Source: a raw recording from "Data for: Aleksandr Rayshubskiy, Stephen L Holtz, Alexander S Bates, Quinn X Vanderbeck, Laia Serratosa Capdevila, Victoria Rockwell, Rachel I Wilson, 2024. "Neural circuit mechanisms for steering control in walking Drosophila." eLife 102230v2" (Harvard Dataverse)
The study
The authors examine neural circuits for steering in walking Drosophila. This collection holds 177 volumetric two-photon trials of the central complex, each 60.5 s, from four experimental and four control flies. It appears designed to activate P-EN1 neurons while imaging E-PG compass neurons, with controls lacking the P-EN1 driver.

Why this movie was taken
It is one of many trials, experimental fly 17, trial 34, not chosen for what it shows. Labels suggest GCaMP6f in E-PG neurons (60D05) and the ATP-gated channel P2X2 in P-EN1 neurons; this is inferred. Top: green is channel 1 (inferred GCaMP6f), magenta the red detector (source unknown). Bottom: green dF/F of the same field, black-red-yellow-white for 0 to 3.4, relative to each pixel's 20th percentile. 250 frames, 0.2421 s each. Inferred pump puffs at 7.4, 20.5 and 56.1 s; substance (presumably ATP), dose and site unrecorded. Each frame averages 3 volumes of 16 planes, so depths overlap. Smoothed, no motion correction, so brain movement can alter dF/F. Neuropil unnamed (possibly the ellipsoid body, oblique); orientation and scale unknown; walking not shown.

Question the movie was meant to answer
Does the green calcium signal change during the trial, where, and does any change bear a relation to the puffs?

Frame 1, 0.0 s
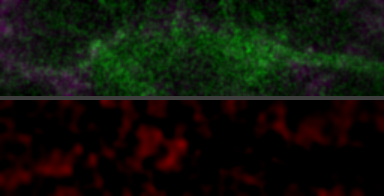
The E-PG neurons, presumably the cells carrying GCaMP6f here, form the fly's compass. In other work, their dendrites tile the ellipsoid body in wedges, and recurrent excitation balanced by broad inhibition confines activity to one bump that tracks heading. E-PG axons carry this signal to the protocerebral bridge, where they drive P-EN neurons. P-EN1 cells also receive turning signals and project back to the ellipsoid body with an offset, so the more active side pushes the bump around as the fly turns. If P-EN1 cells carry P2X2, puffed ATP should open this cation channel and depolarize them, testing whether their drive moves or reshapes E-PG activity.

Before the first puff, the E-PG arbor shows no strong, compact bump. GCaMP fills an arched neuropil, possibly the ellipsoid body seen obliquely, with stronger signal along its flanks and a thin extension leaving one side, perhaps a neurite bundle. That brightness reflects arbor density and indicator level as well as calcium. dF/F is low and patchy; its clearest rise lies inside the arch, away from the brightest flank. This could be a weak bump, but similar patches outside the arch suggest that noise or brain movement contributes. One frame cannot decide.

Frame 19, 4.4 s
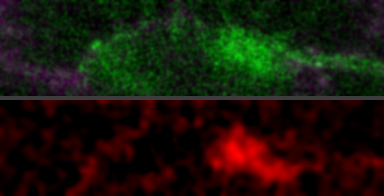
A subset of E-PG neurons has become strongly active, forming a compact bump about 3 s before the first inferred puff, so P2X2 opening by that puff cannot be the cause. The flank beside the neurite bundle stayed near baseline until 3.6 s, then reached a dF/F of about 1.1 by 4.4 s. The arch and bundle hold their positions and the opposite flank does not brighten, so calcium entry explains this better than brain movement.

The weak patch inside the arch was an earlier bump. It strengthened at the arch's crown to about 0.8 by 1.2 s, reaching briefly toward the bundle side while a thin process above the crown brightened with it. It then faded, leaving diffuse weak signal at the crown and opposite flank until about 3 s. No bright intermediate position links it to the new site, so the bump appears to have re-formed there rather than visibly travelled. Recurrent excitation probably amplified the favoured wedges while inhibition held the rest down, perhaps as the fly began moving or its heading input changed, but walking is not shown. This spontaneous change sets the baseline for judging the puffs.

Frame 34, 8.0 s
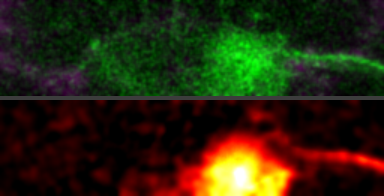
The E-PG neurons answer within about 0.3 s of the first inferred puff, with a far stronger local calcium rise. Their earlier spontaneous bump had slid toward the arch's crown at 4.9–5.3 s and then faded, leaving this flank near baseline at 7.3 s with only weak, diffuse signal opposite. A broad rise of up to 0.8 is already present near the cropped edge of the field at 7.5 s, reaching 2.4 at 7.8 s and the display limit of 3.4 by 8.0 s, perhaps in partly different wedges from before. One thin strand of the neurite bundle also brightens, suggesting that a subset of E-PG cells carries the activity beyond the arbor. The arch stays in place, so movement cannot explain this rise.

The simplest reading is that ATP opened P2X2, and depolarized P-EN1 cells excited nearby E-PG dendrites, with recurrent excitation probably amplifying the response. In other work, activating P-EN neurons reliably raises E-PG calcium (PMC5440168). The opposite flank dims slightly to a low level, consistent with inhibition or a local drive. Chance timing, pressure or a direct ATP effect remain possible; later puffs and driverless controls can test these.

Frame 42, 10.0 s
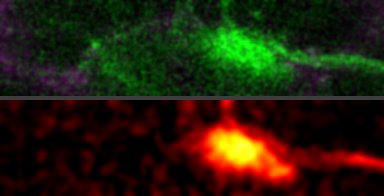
The E-PG population lets its puff-associated bump weaken, then strengthens it again in a neighbouring part of the same flank, nearer the arch's crown. Calcium holds a clipped maximum at about 8.0–8.7 s and falls to a peak dF/F of roughly 1.8 by 9.2 s. By 9.7 s it climbs again, reaching about 2.5 at 10.0 s, while the tissue near the cropped edge goes quiet.

The active set of E-PG cells probably shifts by overlap. The bead above the arch fades with the first phase and a different process above the arch brightens with the second, whereas the bundle strand dims and then partly recovers with the second, as if it served both. The opposite flank stays put, so brain movement is an unlikely cause.

The first fall could reflect waning P2X2 drive, blurred by GCaMP's decay. Offset P-EN1 input may then have helped recruit adjacent wedges, but a heading change could also do so. Activity never leaves the flank during the dip, and its centre moves steadily crownward from 9.0 s, which looks like a glide through overlapping wedges, although a fading bump summed with a rising one could mimic this.

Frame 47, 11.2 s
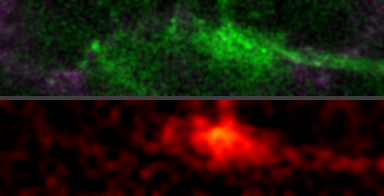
The E-PG bump keeps creeping toward the arch's crown, then weakens. Between 10.0 and 10.7 s its peak calcium mostly holds near a dF/F of 2.5, while the tail beside the neurite bundle dims and the crown-side edge fills in. At 10.7 s weaker activity reaches the crown itself, where a thin process also brightens. This continues the glide through adjoining wedges in the same direction. Offset P-EN1 drive could produce such a shift, as could an ordinary turn; more than 2.5 s after the puff, the two cannot be separated here.

After 10.7 s the peak falls to about 1.7 by 11.2 s, and the bundle and the process above the arch dim too, so the active E-PG cells have probably cut their firing sharply, with GCaMP6f decay smoothing the drop. No rival bump appears on the opposite flank, which argues against a visible jump there. Recurrent support may be waning, as in the spontaneous bump, but activity could also have left the imaged tissue.

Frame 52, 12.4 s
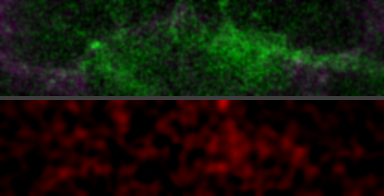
The E-PG neurons let the bump collapse, returning this flank almost to baseline about 5 s after the inferred puff. Peak dF/F drops from roughly 1.7 at 11.2 s to 0.8 at 11.7 s, fast enough that firing has probably nearly stopped and GCaMP6f decay sets much of the remaining slope. The last compact calcium sits at the base of the process above the arch, with a faint patch just beyond the crown at 11.7 s.

A brief, weak recovery to about 1 at 11.9 s lies back toward the neurite bundle, so the glide toward the crown did not continue. By 12.4 s only noise-like patches remain. The arch keeps its shape, and its resting fluorescence persists.

The bump fades without establishing itself on the opposite flank, which favours lost recurrent support over departure, although unseen wedges could hold it. In other work, bump amplitude varies with turning speed (PMC5440168), yet the heading signal persists in flies standing in darkness (PMC9477501), so standing alone would hardly explain a full silence. Any P-EN1 drive evidently did not lock activity here.

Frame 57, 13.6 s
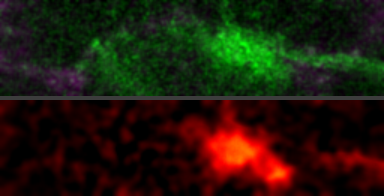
The E-PG neurons rebuild a bump in the flank they had just let go quiet, about 6 s after the last inferred puff and well before the next. A broad patch is already faintly active at 12.6 s, then calcium climbs steadily from a dF/F of about 0.5 to 1.7 by 13.6 s. It grows largely in place, with a second focus strengthening at its outer end on the bundle side. The bundle brightens from 13.4 s, suggesting that active cells carry the signal along their neurites, while the opposite flank stays low.

Recurrent excitation probably amplified a weak input, perhaps as walking resumed. The return to this flank fits a bump that faded in place and kept a subthreshold trace, though the fly's heading cue could also have restored it. This rise resembles the pre-puff bump more than the faster, roughly twofold larger puff-associated response. Re-formation without a new puff weakens the case that the 10 s bump needed P-EN1 stimulation.

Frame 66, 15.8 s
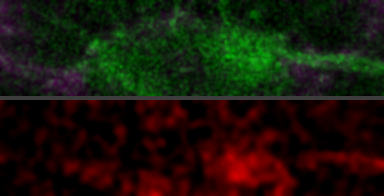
The E-PG bump peaks and then wanes without any new puff. Calcium reaches a dF/F of about 2 by 14.1 s, not far below the 10 s bump, as activity spreads a little toward the arch's crown. That further weakens the case for P-EN1 stimulation behind the 10 s bump, though the first puff response remains larger.

By 14.8 s the peak has more than halved, to about 0.8, then partly recovers to about 1.6 at 15.3 s before falling again to about 0.9. Input to the ring may be waxing and waning, with recurrent excitation failing to hold the bump steady. The recovery sits back toward the bundle and the cropped edge while the crownward part goes quiet, so activity probably retreats among neighbouring wedges.

The neurite bundle stays active, so some E-PG cells probably still carry signal. Faint patches on the opposite flank at 14.6 and 15.8 s accompany the weak moments of the main bump and might mean eased inhibition. The tissue holds its position in plane, although a small axial shift cannot be excluded.

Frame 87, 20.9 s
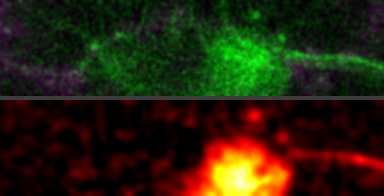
The E-PG neurons answer the second inferred puff much as they did the first, which makes chance timing less likely. After falling near baseline at 16.5 s, they rebuild a modest bump of about 0.9 dF/F by 17.5 s. It then spreads toward the arch's crown, fades to roughly 0.5 by 19.9 s and is hardly distinguishable from noise at 20.4 s. By 20.7 s, about 0.2 s after the puff, a new focus near the cropped edge already reaches 1.6, and by 20.9 s calcium exceeds 3.

The response is centred near the cropped edge rather than on the fading bump, and it again includes the sharp bundle strand and the bead above the arch. Probably the same E-PG cells are recruited despite a different starting state, as expected if P2X2 depolarizes P-EN1 cells that feed particular wedges, with recurrent excitation amplifying their drive. The opposite flank stays quiet, consistent with inhibition.

A pressure-driven axial shift could sharpen the strand, but hardly explains such a large local rise. Direct ATP or mechanical effects on neurons still require driverless controls.

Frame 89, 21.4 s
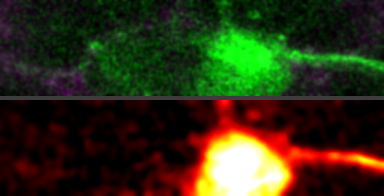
The E-PG neurons are still being driven harder about 0.9 s after the second inferred puff. The core passes the display limit of 3.4 by 21.1 s, and the clipped area nearly doubles by 21.4 s, so the true peak cannot be read from dF/F. This extends the earlier value of about 3 and covers more tissue than the first puff response did.

Activity also spreads toward the arch's upper margin without leaving the tissue near the cropped edge. A process above the arch lights up from 21.1 s, probably the one that accompanied the 10 s bump, while the original bead dims slightly and the bundle strand strengthens. Additional E-PG cells therefore seem to join while the first ones remain active, a broad overlap without the earlier dip. Continuing P-EN1 drive, with its offset projection, plus recurrent excitation could recruit these neighbours; GCaMP6f lag may prolong the apparent rise.

The opposite flank stays quiet, so even this strong drive remains local, as ring-wide inhibition would predict.

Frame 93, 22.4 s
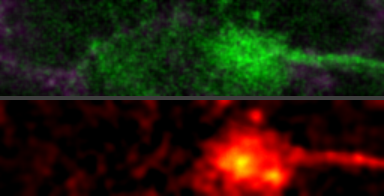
The puff-evoked E-PG bump holds briefly, then collapses largely in place. Its core stays beyond the display limit through 21.9 s, its clipped area widest at 21.6 s and much smaller by 21.9 s. Peak dF/F then falls to about 2.8 at 22.1 s and 2.1 at 22.4 s, with most of the surrounding tissue at 1 to 1.7. So steep a fall suggests that firing has dropped sharply and GCaMP6f decay sets much of the remaining slope, probably as ATP clears or P2X2 drive wanes and inhibition overtakes recurrent excitation.

The bead above the arch rebounds at 21.6 s before fading, so its earlier dimming did not mark its cells switching off. The neighbouring process and the neurite bundle also fade, while the bundle keeps its narrow strand, so the same few neurites still carry most of its signal.

This timing resembles the first response, which had also fallen by 1.8 s after its puff. No separate second bump has formed yet, and the opposite flank shows no compact rise, so activity has not visibly jumped there.

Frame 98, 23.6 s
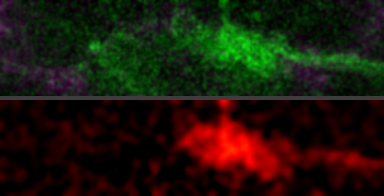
The E-PG bump falls, rebounds and drifts toward the arch's crown without a new puff. Peak calcium drops from a dF/F of about 2.1 to 1.2 by 22.6 s, returns to roughly 2.2 at 23.1 s, then declines to about 1.3 by 23.6 s. The rebound lies farther from the cropped edge, and by 23.6 s activity extends crownward as that edge quiets.

Active membership probably changes too: the bead fades while the neighbouring process brightens. The first puff produced a similar sequence, with rebounds about 2.6 s after both puffs. This partly restores the case, weakened at 13.6 and 15.8 s, that the 10 s bump was a delayed puff effect. Offset P-EN1 feedback could recruit adjacent wedges as direct drive wanes, though two examples cannot exclude turning.

The bundle strand dims and recovers together with the flank, and the tissue holds its position, so the dip is probably a real lapse in firing. The opposite flank forms no bump.

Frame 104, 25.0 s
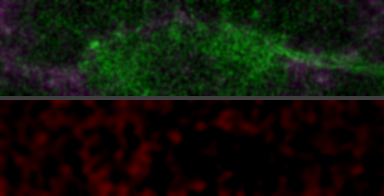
The E-PG neurons briefly concentrate their activity into a tighter, stronger bump, then shut it down almost completely. From 23.6 to 23.8 s, calcium retreats from the bundle-side flank and the neurite bundle dims. By 24.1–24.3 s, the crownward part has strengthened from a peak dF/F of about 1.3 to 1.9. Recurrent excitation probably strengthened a few favoured wedges while inhibition trimmed their neighbours.

After 24.3 s the bump collapses largely in place, to about 1.4 at 24.5 s, 0.9 at 24.8 s and baseline by 25.0 s. E-PG firing has probably almost stopped, leaving GCaMP6f decay. The process above the arch fades too, supporting loss of activity in the same cells.

This resembles the first puff's sequence: a crownward shift, then collapse 4.5–5 s afterward. Waning P-EN1 drive could explain it, though the fly stopping could as well. Faint, scattered signal on the opposite flank at 25.0 s forms no bump; the last step is the most abrupt, and with the bundle looking thinner a slight axial shift may exaggerate it.

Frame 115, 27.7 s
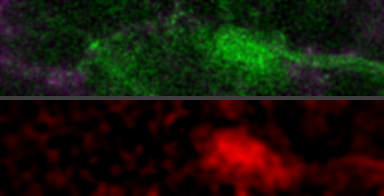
The E-PG neurons stay almost silent for nearly two seconds, then rebuild a bump in the same flank, about 7 s after the second inferred puff. A weak rise at 25.5 s does not take hold, and only noise-like patches remain through 26.7 s while the arch and bundle stay in view. The collapse at 25.0 s was therefore a real loss of activity, not chiefly axial movement.

Calcium reaches a dF/F of about 0.5 near the bundle side by 27.2 s, then about 1.2 by 27.7 s as activity fills in toward the crown. The neurite bundle brightens too, so active cells probably carry the signal along their neurites. The opposite flank dims slightly, as broad inhibition would predict, though noise limits this.

Recurrent excitation probably amplified returning input, perhaps with walking. Silence and re-formation followed both puffs, but this quiet spell is longer and the pre-puff bump also arose unaided, so lingering P-EN1 drive is not needed.

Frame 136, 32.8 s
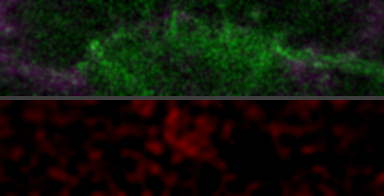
The E-PG neurons lose their rebuilt bump, rebuild a second, weaker one, and fall silent, with no new puff. Calcium peaks at a dF/F of about 1.3 at 28.4 s, split toward the bundle side by 28.7 s, but by 29.2 s only a faint remnant lies near the cropped edge. A modest bump returns in the same flank at 29.9 s, flickers to about 0.5 at 30.1 s and recovers to about 1 at 30.4–30.6 s before breaking into noise by about 31.6 s. Input probably keeps favouring these wedges but holds the bump only for a second or so, too weakly for recurrent excitation to sustain it.

At 32.8 s a weak patch of about 0.4 appears at the arch's crown, with a thin process above it, while the usual flank sits at its floor. The process brightens with the crown tissue elsewhere in the trial, as its own neurites would, so E-PG activity may be shifting crownward. No bright path links the two sites, and one frame cannot establish a shift.

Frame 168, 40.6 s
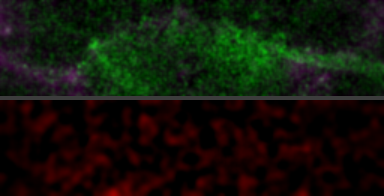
The E-PG neurons repeatedly rebuild and lose a modest bump, more than 12 s after the last inferred puff. The crown patch grows and moves onto the crownward part of the usual flank, reaching a dF/F of 1.3 at 33.5 s; it flickers off at 33.8 s, returns near 0.8 at 34.0 s and is gone by 35 s. Activity re-forms nearer the bundle by 36.2–36.7 s, lapses for a frame, then sits crownward, near 1, at 37.2–37.9 s. It is back bundle-side at 38.9–39.4 s and fades by 40.6 s. These shifts probably reflect changing heading input, with recurrent excitation amplifying different wedges; the gaps suggest re-formation more than gliding. Because crownward activity occurs without a puff, that at 10 and 23 s is weaker evidence for offset P-EN1 drive.

At 35.5 s a weak patch of about 0.7 lies beyond the crown, toward the opposite flank, while the usual flank is silent, modestly favouring displaced activity. The small spot at the opposite flank's cropped edge at 40.6 s is too isolated to call a bump. All peaks stay well under half of the puff responses.

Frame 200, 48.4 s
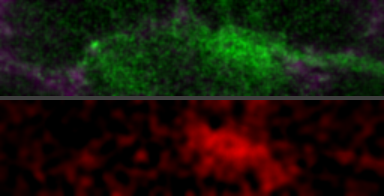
The E-PG neurons keep cycling between silence and a modest bump with no new puff, ending with one of their broader spontaneous bumps nearly 28 s after the last. Almost the whole usual flank is silent from 41.8 to 42.8 s. Calcium then rises there to a dF/F of about 0.6 by 43.2 s and 1.0 at 43.7 s, holds near 0.7 slightly crownward at 44.5 s, and is lost by 45.7 s. By 48.4 s it reaches about 0.9, from near the crown to the bundle-side edge, probably because returning input is again amplified by recurrent excitation.

During both silences the opposite flank brightens faintly and broadly, at 42.0–42.5 and 46.7–46.9 s, and at 47.1 s a small patch lights the crown with a thin process above it. No compact bump forms there, but the tissue holds its position and the process brightens with the crown, so weak E-PG activity displaced toward those wedges is likelier than axial movement. These spontaneous bumps stay far below both puff responses.

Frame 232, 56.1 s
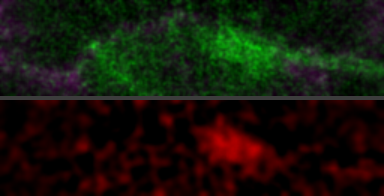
The E-PG neurons lose their broad bump, rebuild it, carry it toward the crown and show weak activity beyond it, before activity returns to the usual flank just as the third puff is due. That flank is silent from 49.1 to 50.8 s, while weak signal lies at the crown and toward the opposite flank. A bump of about 1 dF/F forms on the usual flank at 51.3–51.5 s, slides crownward by 52.5 s and weakens there by 53.5 s. After about half a second of noise, a weak, broad patch lies beyond the crown, toward the opposite flank, at 54.7–55.4 s, while the usual flank is silent.

This ordered sequence supports displaced activity, perhaps during a turn. The crownward part looks like a glide, with the thin crown process brightening as the bump nears it; the gap leaves the last step uncertain. Silence here means only the lowest fifth of this tissue's own values, not necessarily inhibition.

At 56.1 s the bump, about 0.8, sits away from the cropped edge where both puff responses centred. It is probably spontaneous, since it is already present in a frame that falls mostly before the puff.

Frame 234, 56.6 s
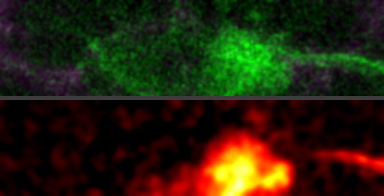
The E-PG neurons answer a third inferred puff, again within about half a second and on the same side of the arch. The bump first grows from a dF/F of about 0.8 to 1.1 by 56.4 s. Part of that step may be spontaneous, but activity also appears near the cropped edge and bundle side, where the earlier responses began, so the response has probably started. By 56.6 s calcium jumps to about 3, centred near the cropped edge. The sharp bundle strand returns, with only a faint bead above the arch.

Three responses from different starting states make chance an unlikely explanation and suggest that each puff recruits overlapping E-PG cells. This fits ATP-driven P-EN1 input to particular wedges, amplified by recurrent excitation. Weak activity also spreads along the cropped edge into the arch, but the opposite flank forms no bump, consistent with broad inhibition.

The arch holds its position, so movement cannot explain the main rise. Repetition cannot exclude pressure or direct ATP effects; driverless controls must.

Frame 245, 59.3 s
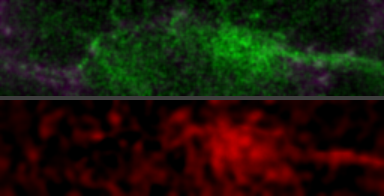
The puff-evoked E-PG response peaks, then decays to the level of a modest spontaneous bump about 3 s after the third inferred puff. By 56.9 s its core passes the display limit near the cropped edge, widest at 57.3 s. The bundle strand strengthens to about 2 dF/F, and the bead above the arch, faint at 56.6 s, now brightens clearly, so this puff too probably recruits the same E-PG cells.

The saturated core shrinks by 57.6 s. Calcium then falls to roughly 2.5 at 57.8 s, 1.8 at 58.3 s and 1.5 at 58.8 s, as expected if P2X2 drive wanes and GCaMP6f decay smooths the fall. It pauses near 1.6 at 59.0 s, before dropping to about 0.8 at 59.3 s. Through 58–59 s the centre creeps away from the cropped edge toward the crown, as it did after both earlier puffs, but this time the second phase is only a shoulder about 2.7–2.9 s after the puff. The crownward creep therefore looks repeatable, while its strength may depend on heading or internal state; ordinary turning could still produce it.

No bump appears opposite. The crown process brightens at 59.3 s along with weak signal in the crown itself.

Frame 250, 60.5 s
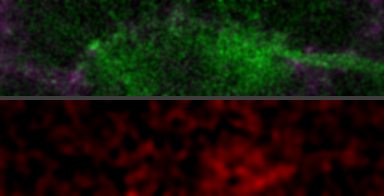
The E-PG neurons let the remaining bump wane slowly, without a rebound in this last second, as the trial ends 4.4 s after the third inferred puff. A peak dF/F of about 0.8 at 59.3 s matches many spontaneous bumps, and it persists near that level through 60.0 s before slipping slightly, to about 0.7. A fall this shallow, after the steep one, suggests that some E-PG cells keep firing weakly, perhaps on ordinary heading input, rather than GCaMP6f decay alone. The neurite bundle dims by 59.8 s, and the upper flank then quiets, leaving a weak patch toward the cropped edge; that shift is too close to frame-to-frame noise to call a bump movement. The opposite flank stays without a bump.

Across the trial, strong, local calcium rises reliably follow all three puffs, as P2X2-driven P-EN1 input would predict. A crownward creep follows each of them too, but its strength varies, and similar shifts arise without a puff. Driverless controls must establish whether P-EN1 is the cause.

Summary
E-PG neurons hold the fly's heading as a local bump of activity, sustained in other work by recurrent excitation and broad inhibition; P-EN1 input normally shifts it. Here, the presumed E-PG arbor showed a weak bump at the arch's crown at about 1 s, then formed a stronger one spontaneously at 4.4 s on the flank beside the neurite bundle, and lost it by 6.3 s.

Within about 0.2–0.5 s of each inferred puff (7.4, 20.5 and 56.1 s), calcium rose on that flank, near the cropped edge, soon passing the display limit of 3.4. Each response then faded while creeping crownward. The first two rebounded clearly about 2.6 s after the puff and collapsed by 12.4 and 25.0 s; the third showed only a shoulder, leaving weak activity at 60.5 s. Between puffs, modest bumps formed and faded, peaking near 2 at 14.1 s and at about 1.3 or less from 27 to 56 s. ATP opening P2X2 on P-EN1 cells probably drove the large responses; in other work, activating P-EN neurons raises E-PG calcium (PMC5440168).

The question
Yes for change, place and timing; not for cause. The calcium signal changes mainly on the bundle-side flank, its neurites and the bead above the arch. The opposite flank never forms a compact bump, but it brightens faintly when the usual flank is silent. The three largest rises follow the three inferred puffs, visible from 7.5, 20.7 and 56.4 s. Smaller bumps at 4.4, 14.1, 28.4 and 33.5 s, and others up to 56 s, arise without a new puff. In another trial of this fly, all five puffs drew a similar rise on the same flank. In two trials of one driverless control fly, 19 of 20 puffs drew no rise beyond chance, and one preceded a large rise. That favours P-EN1, but puff times, dose and genotype are inferred, and in a trial of another experimental fly the rises after puffs were not clearly above its spontaneous ones.

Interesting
First, all three puffs recruit the same bundle strand and the bead above the arch, although E-PG activity beforehand differed. A fixed set of E-PG cells may receive the strongest drive, set by wiring or by ATP spread. I am fairly confident of the repetition, not the cause. Moving the pipette while imaging the whole ring would test it.

Second, spontaneous bumps repeatedly vanish and return to the same flank, and weak signal appears at the crown and opposite side in several of the silences. Part of the bump may move there, into wedges poorly captured by this view, rather than switch off. The opposition between the two sides exceeds chance, but the opposite signal is faint; walking records and whole-ring imaging would help.

Third, crownward creep follows all three puffs, with rebounds of unequal strength. Offset P-EN1 feedback might recruit neighbouring wedges more in some states, or the fly may simply have turned. My confidence is low, since crownward shifts also occur without puffs. Aligning many trials to puffs and turning, against controls, would separate these.

